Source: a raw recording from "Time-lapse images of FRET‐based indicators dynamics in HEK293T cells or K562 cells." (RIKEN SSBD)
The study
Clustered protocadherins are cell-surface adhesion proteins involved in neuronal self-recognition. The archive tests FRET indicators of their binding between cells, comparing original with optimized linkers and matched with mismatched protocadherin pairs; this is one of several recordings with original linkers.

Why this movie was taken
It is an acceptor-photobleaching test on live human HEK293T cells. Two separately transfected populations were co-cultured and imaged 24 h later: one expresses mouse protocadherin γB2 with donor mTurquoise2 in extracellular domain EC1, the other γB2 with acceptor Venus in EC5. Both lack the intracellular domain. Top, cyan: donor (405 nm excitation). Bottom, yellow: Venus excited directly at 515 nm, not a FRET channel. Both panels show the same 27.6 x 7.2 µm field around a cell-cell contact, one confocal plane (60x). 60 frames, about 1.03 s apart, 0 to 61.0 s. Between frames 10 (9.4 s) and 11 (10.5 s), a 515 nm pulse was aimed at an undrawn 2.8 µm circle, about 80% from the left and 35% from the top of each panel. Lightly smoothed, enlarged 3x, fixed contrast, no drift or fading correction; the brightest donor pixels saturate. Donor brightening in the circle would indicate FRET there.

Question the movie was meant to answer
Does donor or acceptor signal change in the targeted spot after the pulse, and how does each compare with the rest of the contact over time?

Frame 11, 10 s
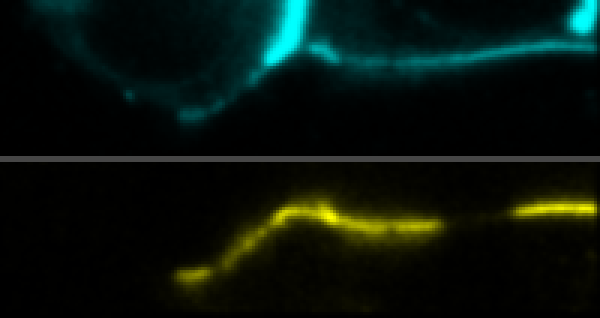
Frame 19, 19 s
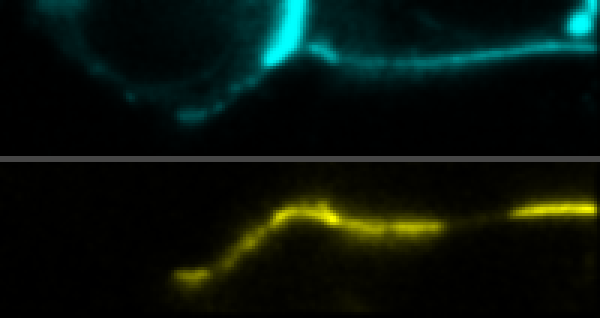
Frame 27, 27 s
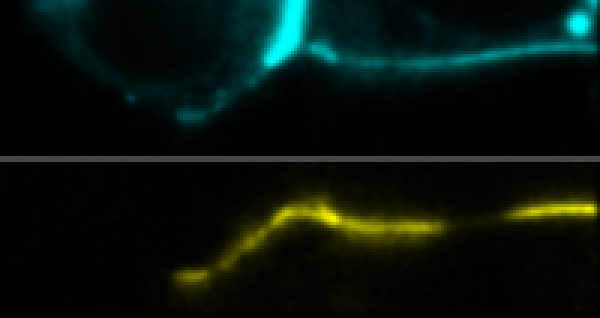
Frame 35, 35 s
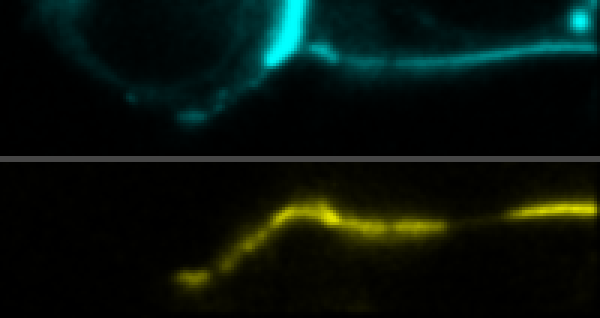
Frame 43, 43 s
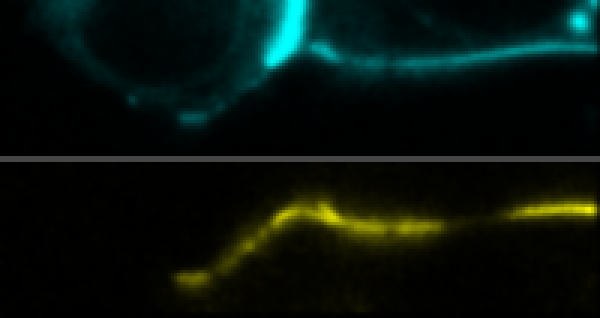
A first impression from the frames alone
Acceptor γB2 mixes only at the patch edges while the centre stays bleached, despite lacking the intracellular domain. Seen: Venus falls to about 9% and stays near 11-14% for about 51 s, while the borders widen from about 0.7 to 1.3-1.5 µm and Venus within a micrometre of the patch fades more than the distant contact. Loss outside with slight gain inside is what local exchange predicts. Inference: most acceptor γB2 is retained by extracellular pairing or lattice contacts, because anchoring through the missing domain cannot do it. A rough diffusion reading is 0.005 µm²/s. Crowding, a bleached column above and below the plane, and slow focus drift are alternatives.

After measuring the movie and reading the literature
Tailless protocadherin barely moves within cell contacts
In six of six recordings a bleached spot in a contact between two cells hardly refilled for 50 seconds, although the adhesion protein carrying the dye has no intracellular part, and clear creeping-in at both edges was seen in only one of them.

Not tested, and needed for the cause: unpaired or pairing-deficient gammaB2, a non-adhesive protein at the same contact, and fixed cells. None is available, so what holds the protein is inference.

The contact joins a donor cell and an acceptor cell, both with protocadherin gammaB2 lacking its intracellular domain. A pulse bleached Venus in a short stretch. The first reader saw the centre stay dark while the borders softened; both hold in the pixels.

Venus in the core falls to about 10% and is still 11-12% at 61 s. Relative to the distant contact it rises from 0.10 to 0.14 within about 8 s and then nearly stops at 0.15. The quick step suits reversible Venus dark states, a known type of artefact, or a small mobile pool. The borders widen steadily, and gain inside (+0.125 um) matches loss outside (-0.138 um), as local exchange predicts. D is 0.0014-0.0055 um2/s by edge and fit.

The dark core repeats in 5 of 5 other movies, with both linker versions. The two-sided mixing repeats in none. Of 11 measurable edges, 6 broaden, 4 do not change and 1 sharpens. Sharpening cannot be diffusion, so geometry or focus can produce changes not far smaller than the signal. In the main movie the contact's width is constant and time predicts edge width better than donor texture, but the two are collinear. Border exchange is therefore likely in this contact, not proven, and not general.

Retention is the stronger result. Protein moving like LI-cadherin in HEK293 contacts (0.12 um2/s) would have lifted the core to 0.48-0.62; such a pool is at most 3-13% by movie. Tailless E-cadherin also recovers fast, whereas tailless gammaB2 stays. Ectodomain assembly is a plausible reason: gammaB4 without its intracellular domain builds ordered arrays between HEK293 cells. Speaking against a pairing-specific cause, off-contact Venus in 190220_03 also failed to refill. Crowding and a bleached column beyond the optical section remain open.

The source paper uses these recordings for FRET efficiency. Its Fig. 2d caption says Venus in the patch is plotted over time, so non-recovery is probably visible, but the text read does not discuss mobility. My searches found no protocadherin mobility measurement at contacts. Immobile adhesion proteins in junctions are well known, so this is a new case of a known kind, worth FRAP with trans- and cis-deficient gammaB2.

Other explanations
1) Slow axial drift or contact tilt, sampling a bleach cone that is blurrier off-plane. For: initial sigma already 0.45 um; donor texture changes with time (r = -0.82 with time in the main movie) and alone leaves 22-56% of sigma squared unexplained; one edge elsewhere sharpens (190214_08 left, D -0.0009, interval excludes 0), which diffusion cannot do. Against: time alone explains more (10-24% unexplained) and texture adds almost nothing; in other movies similar texture loss comes without broadening (190220_03, r -0.93); perpendicular width is constant; gain matches loss. Time and focus are collinear, so not excluded: about 30%.
2) Column bleached above and below the plane: delays refilling from those directions; single-plane data cannot exclude it. It makes D and the mobile pool lower bounds.
3) Crowding or confinement at a tight contact: would hold any protein; untested, about 30% for the retention.
4) Reversible Venus dark states: suits the quick core rise (0.10 to 0.13-0.14 in under 10 s, seen in most movies); photoswitching on a seconds scale is a known FRAP artefact shown for GFP and discussed for YFP (PMC4169462). A small mobile pool is the alternative. Does not explain late edge widening.
5) Imaging fading alone: scales the profile but does not widen edges; rejected.
6) Translation along the contact: about 0.3 um in 190214_02; not in the main movie (0.03 um or less).

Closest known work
Nearest: PMC3478510 (opened, passages): LI-cadherin, short tail, HEK293 contacts, FRAP; refills within minutes, D 0.12 um2/s in contact, 0.42 free. Same cell line and logic, opposite outcome. It cites E-cadherin with up to 90% immobile in mature plaques, or about 0.0007 um2/s.
PMC11830823 (opened, passages): gammaB4 without intracellular domain forms ordered arrays between HEK293 cells; static structure, no mobility passage found.
PMC4728362 (opened, passages): E-cadherin 59% immobile at junctions; tailless mutant drops to the non-functional level and recovers fast. Here a tailless protein stays.
PMC8593154 (opened): source, same movies, FRET only.
PMC5106212 (opened, passages): gamma-protocadherin structures and zipper model. 
PMC10544333, PMC3847041, PMC4660814 (opened by keyword): no protocadherin FRAP passage found. PMC4169462 (opened, passages): photoswitching in FRAP.
Left as new: a quantified bound on mobility of a tailless clustered protocadherin in a contact, from 6 movies.

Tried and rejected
Right edge of 190220_03 is too short to fit. First focus script failed on a library argument, redone. Off-contact Venus in 190220_03 was tried as a mobile positive control and did not recover, so it cannot serve; simulated diffusion was used instead, and shows that D of 0.01 or more for the whole population would have raised the core to about 0.20 in the main movie, versus 0.149 seen. An earlier fast-pool bound of 1-8% left out the first seconds; including them gives 3-13%. Mass balance including the first seconds gave +0.25 versus -0.15. Forward fits without translation misled for 190214_02. Free-plateau and fixed-core fits differ about 1.5-fold in D.
Projection and averaging: no projection, one confocal plane, but optical section thickness and the bleach cone mix depths and could shape the edges. Smoothing (0.11 um) and frame averaging are the same throughout, so they cannot create growth over time. The movie is the full 60 frames; a longer recovery is not recorded.

